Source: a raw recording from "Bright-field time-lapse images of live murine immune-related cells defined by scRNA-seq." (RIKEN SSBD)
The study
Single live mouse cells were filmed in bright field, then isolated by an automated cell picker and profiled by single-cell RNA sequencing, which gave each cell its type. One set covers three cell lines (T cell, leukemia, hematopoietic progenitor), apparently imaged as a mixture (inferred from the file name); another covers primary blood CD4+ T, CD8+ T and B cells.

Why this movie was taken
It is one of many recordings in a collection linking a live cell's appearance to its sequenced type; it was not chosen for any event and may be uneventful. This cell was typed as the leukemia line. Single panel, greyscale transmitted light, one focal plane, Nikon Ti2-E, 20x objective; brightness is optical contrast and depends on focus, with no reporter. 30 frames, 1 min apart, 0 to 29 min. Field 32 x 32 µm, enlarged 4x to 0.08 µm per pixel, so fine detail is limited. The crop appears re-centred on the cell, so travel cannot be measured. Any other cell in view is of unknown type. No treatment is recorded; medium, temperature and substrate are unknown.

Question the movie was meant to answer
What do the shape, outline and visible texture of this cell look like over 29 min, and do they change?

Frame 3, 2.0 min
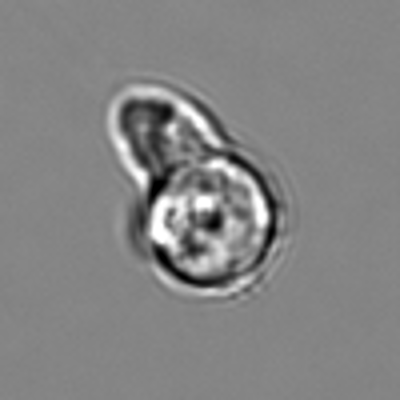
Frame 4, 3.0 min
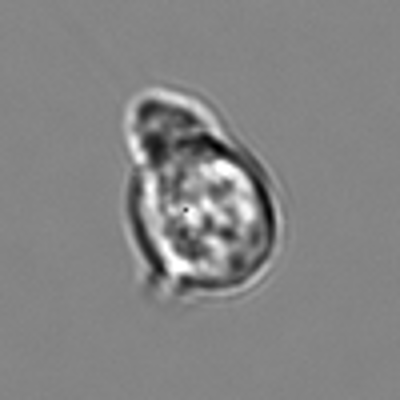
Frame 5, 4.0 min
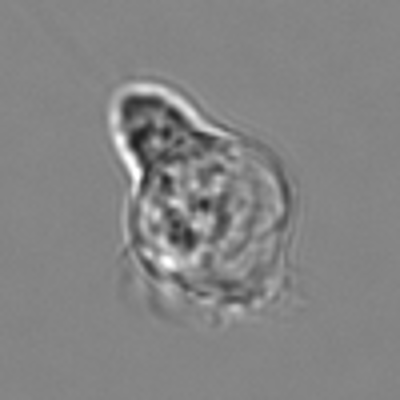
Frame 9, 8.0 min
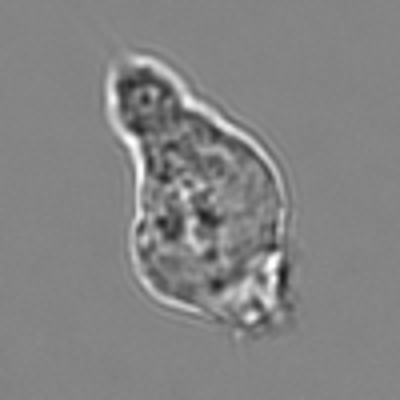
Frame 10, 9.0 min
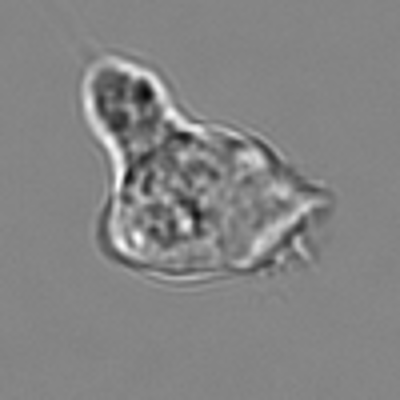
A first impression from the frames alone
After each of the first three body roundings the lobe shortens one minute later and a flank fills out; the sequence stops after about 20 min. Frames: the body rounds at 2, 10 and 16 min while the lobe is still long. In the next frame each time (3, 11, 17 min) the exposed lobe is shorter and a flank has bulged. At 12 min the lobe is fully withdrawn. After the roundings at 21 and 27 min the lobe keeps its length at 22 and 28 min. Inference: contraction may start in the body and reach the rear later, sending pressure to a weak flank. The later failure would mean the neck has become a mechanical barrier. In other cells, cortical pressure can drive bulges where the cortex is weak. Three events sampled at 1 min are few, and a raised body sliding over the lobe could also shorten its exposed length.

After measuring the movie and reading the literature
Apparent tail shortening may be partly hidden tail
In one crawling leukemia cell the visible tail shortened after three chosen moments, but not as a rule after the body rounded, and mostly while the body was out of the tail's focal plane, so the tail may have been partly covered rather than squeezed; this movie cannot prove which.

No test here can separate a lobe that shortens from a lobe that is covered: that needs z-stacks or a marker, and the record has one focal plane. I also placed the lobe-body junction by hand, at the dark rim when there was one, which favours my own reading.

The cell has the hand-mirror form of a polarised white blood cell, with a dense rear lobe from which thin fibres run across the dish. The first reader's lengths hold: 3 of 3 named drops are present (6.3 to 4.3, 7.2 to 2.8, 5.0 to 2.8 µm) and the two later minutes have none, by hand and by an automatic proxy.

The rule does not hold. Of the five named minutes, 2 and 27 are round by aspect ratio, 10 and 16 are average, and 21 is among the most elongated. The round body at 6 min is followed by nothing. Drops follow 2 of the 10 roundest frames and 3 of the other 19. Circularity does precede a short lobe by a minute (rho -0.56), but not its change. A flank fills unusually only after 10 min; the largest gain is after 27 min, without shortening. The neck is not narrower late than early where it can be measured.

What separates short from long frames is a dark body rim, seen in 13 of 30 frames while the lobe mostly keeps its bright halo. All 10 short-lobe frames are among them by hand, and 7 of 13 against 2 of 17 by the proxy. I infer that the body then lies at another height and covers some of the lobe. Projection of a three-dimensional cell into one plane could thus have produced the finding.

Several results weaken this. The 13 frames are two blocks of time (circular-shift p about 0.07). By the proxy, drops also start in 4 of 16 other frames. Rim sign does not predict the next change (rho 0.05), and leads length by a minute rather than matching it. The dark junction I took as overlap follows rim darkness, and within the 13 frames its link to length is not significant (p 0.12). Body area tends to rise as the lobe shortens, which fits retraction as well. I therefore put overlap at about 60%.

A second tethered leukemia cell goes either way after rounding, and a third loses a lobe after one rounding, so real retraction occurs. The nearest paper opened, on fly fat body cells, shows rear contractile waves that round or elongate cells. What remains new is an untested link in one cell.

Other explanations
1) True rear retraction into the body, alone or with covering, as main cause: about 30%. For: body area rises after each named minute (116->127, 146->174, 159->168 µm2) and over the movie tends to rise as the lobe shortens (rho -0.36, p 0.05); rim sign leads by 1 min; plate8_49 loses a lobe after one rounding. Against: area is split at the same junction, so covering gives the same; total area is 163->154, 194->197, 193->183; the lobe reappears within 1 min at 13 min. 2) Contraction travelling from body to rear, then a neck barrier: about 5%. Against: counts above; flank gain is not special; neck width, where usable, is 7.2-8.7 µm at 3-9 min and 7.5-8.7 at 25-29 min, so no late narrowing (unreliable where the line crosses the body). Pressure and contraction are untested. 3) Whole-field focus change as the cause: about 5%; lobe halo persists at 10-20 min except 12 min (48), and a focus change is likely at 23 min (47).

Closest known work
Nearest opened: PMC12148041 (passages), Drosophila fat body cells: stochastic actomyosin waves at the rear cause elongation or rounding, and the authors speculate on pressure-driven elongation. Same: rounding linked to rear contraction; differs: other cell, reporters, waves peak at the rear, no anchored lobe. PMC2276041 (passages): T-cell hand-mirror shape, 3-5 µm uropod that transiently anchors the cell; same form, no such sequence in passages read. PMC3808352 (passages): neutrophil uropod retraction through filamin-A, RhoA and myosin. PMC9763939 (passages): human B-cell leukemia lines with pronounced uropods in confinement. PMC4598863 (not opened, abstract): rear cortex resists blebbing in Dictyostelium. PMC9337749 (opened): only reference-list hits, not used. Left as new: only an untested link, in one cell, between body height and exposed lobe length.

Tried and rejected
Automatic opening to isolate the body (core too coarse). Inscribed-circle length is unreliable for elongated bodies (7.2 µm at 15 min against 2.9 by hand; 8.3->3.2 at 0->1 min), kept as a junction-free check. Annotation-error draws (92, 100, 95% of named drops exceed 1 µm with 0.5 µm error) test random error only, not bias. Junction darkness as proof of overlap: not independent of rim darkness. Neck width: mask line crosses the body at 0-2, 10-11, 19-24 min. Fibres as a position mark: no usable point along them, and the crop moves. plate14_24: too rough for statistics.

